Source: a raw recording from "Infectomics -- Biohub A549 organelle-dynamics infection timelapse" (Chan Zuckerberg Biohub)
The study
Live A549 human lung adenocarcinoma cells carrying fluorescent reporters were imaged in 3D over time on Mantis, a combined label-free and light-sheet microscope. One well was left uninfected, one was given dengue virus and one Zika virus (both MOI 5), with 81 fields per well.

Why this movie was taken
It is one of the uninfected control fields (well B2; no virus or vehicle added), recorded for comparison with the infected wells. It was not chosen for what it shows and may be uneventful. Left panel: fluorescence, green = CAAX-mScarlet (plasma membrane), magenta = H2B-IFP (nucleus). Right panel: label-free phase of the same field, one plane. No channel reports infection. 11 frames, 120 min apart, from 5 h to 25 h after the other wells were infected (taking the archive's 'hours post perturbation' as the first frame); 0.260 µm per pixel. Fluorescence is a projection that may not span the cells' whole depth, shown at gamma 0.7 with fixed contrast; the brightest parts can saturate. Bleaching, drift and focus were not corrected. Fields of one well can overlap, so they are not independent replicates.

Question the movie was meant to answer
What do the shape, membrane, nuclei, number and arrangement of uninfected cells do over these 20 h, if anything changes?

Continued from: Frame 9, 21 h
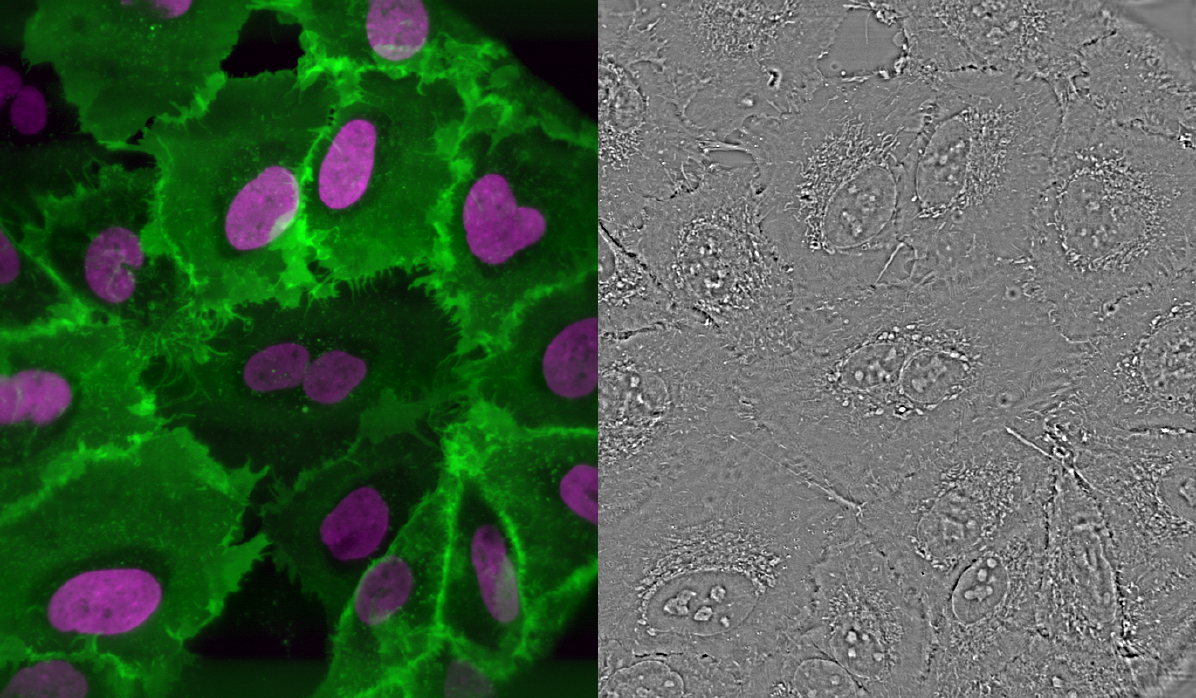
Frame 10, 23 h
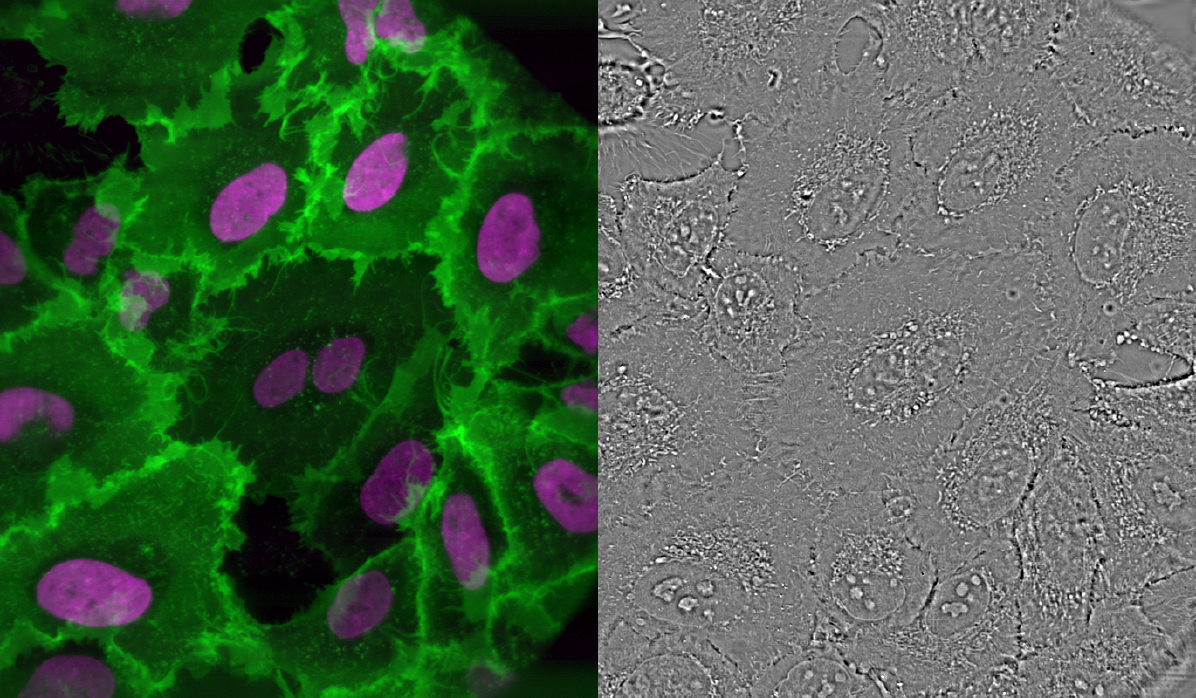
The uninfected sheet is proliferating: two cells probably divided between frames. Where the left neighbour had one nucleus, two smaller ones of nearly equal H2B content lie in compact adjoining cells on either side of its former position. At the right margin two small nuclei flank a newly opened gap; a neighbouring field that overlaps this edge shows one nucleus there at 21 h and two of about half its area and H2B content now. Mitosis can fit within two hours, but no condensed chromosomes or cytokinesis were caught. A second nucleus at the top is less clear and may belong to an entering cell.

At the upper left, the second binucleate cell has rounded up, leaving fine radial fibres on the substrate in phase and its two nuclei no longer visible in H2B, perhaps because they rose beyond the projected depth. This suits mitotic rounding; most binucleate cancer cells followed in one study did enter mitosis (PMC3208627). Detaching interphase cells leave similar fibres (PMC10165398), so detachment or death is possible.

Elsewhere, spreading cells have shrunk the upper gap to a small hole. The notched nucleus has become nearly oval, so its cleft is probably reversible. The central binucleate pair has separated slightly again. The dark area beside the lower-left cell still contains the reporter-poor cell in phase.

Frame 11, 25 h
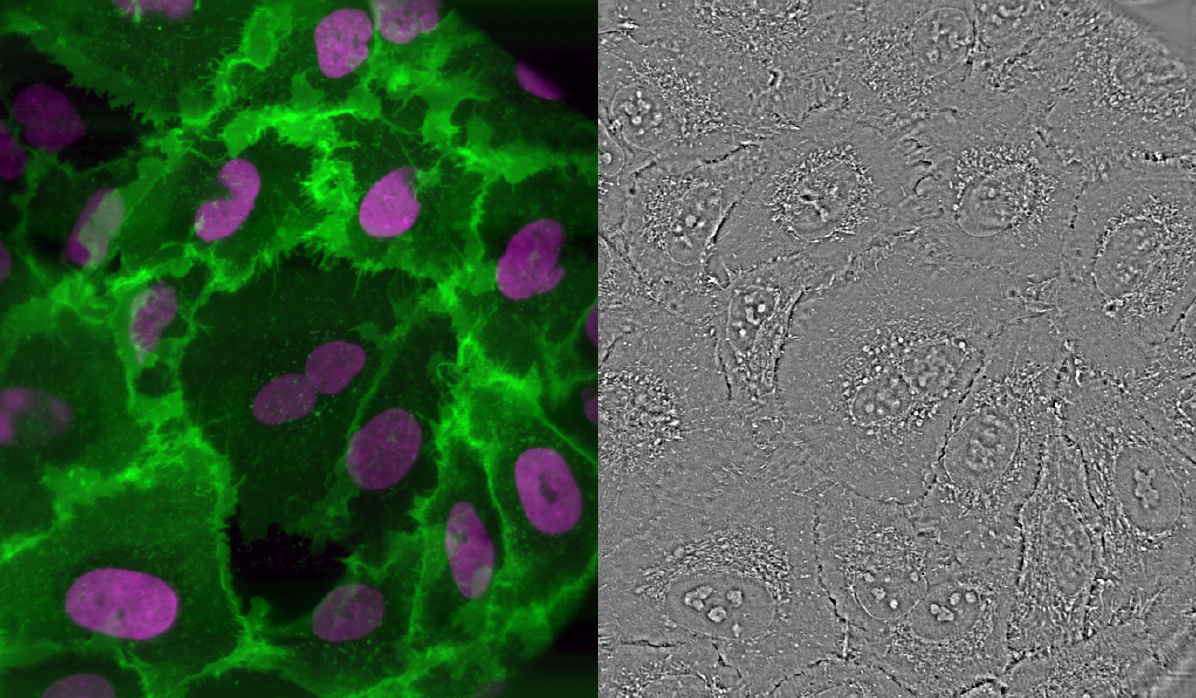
The rounded upper-left cell has respread, most likely after mitosis. Two H2B-labelled nuclei lie in its place, and phase shows flattened, nucleolus-bearing cytoplasm over the substrate that had carried the radial fibres. Two nuclei alone prove little, since this cell was binucleate before rounding; but the one fully in view is about twice the area of either earlier nucleus and carries more H2B. That fits a binucleate mother pooling both chromosome sets and making two mononucleate daughters. The separation was missed, so respreading without division is not excluded, but death is.

The probable daughters of the left neighbour have moved apart and lengthened, as expected for post-mitotic respreading.

Spreading cells have sealed the upper hole and the gap at the right margin. The central nucleus looks C-shaped in H2B, but its phase outline stays oval and a third of its signal is gone, so part of it probably lies outside the projection. The notched nucleus is cleft again, with some signal lost too. The binucleate pair touches again inside one granule zone, without a CAAX border between them. The weakly labelled cell's nucleus has moved toward that pair, closing from about 37 to 26 µm, and no nearer the reporter-poor cell.

Over 20 h, these uninfected cells migrated, remodelled contacts and divided several times, without a clear death.

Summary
These A549 cells close a loose sheet by crawling, spreading, dividing and renegotiating borders. Their leading edges probably extend by actin-driven protrusion, while adhesions hold trailing edges until they retract. At 5 h, spread interphase cells left about a third of the field bare. By 11 h they had more shared contacts, and the brightest cell's smooth concave margin suggested tension between adhesions. By 15 h that cell had shortened and its margin had become spiky, probably after an adhesion released. From 17 to 21 h, cells alternately advanced and withdrew, so ragged overlaps became straighter CAAX lines and then ragged again. Nuclei moved, turned and changed shape with their cells.

Division began early. A cell at the lower-right margin rounded at 9 h on a fan of retraction fibres, and two daughter nuclei followed by 11 to 13 h. Between 21 and 23 h the left neighbour and a right-margin cell each gave way to two smaller nuclei. The upper-left cell, binucleate from 5 h, rounded at 23 h and had respread by 25 h with larger nuclei, suggesting that it divided too. By 25 h the sheet was nearly closed. The central binucleate cell's nuclei stayed paired throughout, and no clear death appeared.

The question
The movie answers partly. Shape and arrangement are clear: cells were mostly flat and motile, and bare substrate in phase fell from about 32% of the field at 5 h to 13% at 11 h and 3% at 17 h. CAAX-mScarlet showed changing ruffles, strands and overlaps, but does not identify mature junctions. H2B-IFP showed interphase nuclei with varying outlines. Visible nuclei rose from about 16 to 22, but cells crossed the field edges, and reporter-poor cells seen in phase from 7 h onward escaped the fluorescence count. Four divisions are probable. Those at 9 to 11 h and at the right margin are supported by an overlapping field of the same well, which also shows a condensed mitotic figure just outside this view at 13 h. Two-hour sampling missed chromosome separation here, and one field cannot give reliable division or death rates.

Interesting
1. Two cells were binucleate, and they fared differently. The central one kept two paired nuclei inside one granule zone for 20 h; the upper-left one rounded after about 16 h and respread. Failed cytokinesis or fusion could have produced either before recording. I am fairly confident that the central cell is one cell, and moderately confident that the other divided. In other cancer lines most induced binucleate cells entered mitosis (PMC3208627). Faster volumetric imaging would show whether the upper-left cell pooled its chromosomes and made two mononucleate daughters.

2. Nuclear notches deepened and relaxed as cells moved, suggesting cytoskeletal forces on compliant nuclei. I am moderately confident in reversibility for the notched cell. The central nucleus's C shape at 25 h is probably not real: its phase outline stays oval and about a third of its H2B signal is missing, so incomplete projection is likely. Full z-stacks, lamin staining and myosin inhibition or LINC disruption would test this.

3. The crescent at 13 h and closed membrane ring at 15 h were gone by the next frame, suggesting dorsal ruffles. A549 cells carry mutant KRAS and have been reported to show high macropinocytosis (reviewed in PMC8771556); uptake here is still a guess. Imaging fluorescent dextran every minute, with and without EIPA, would test it.

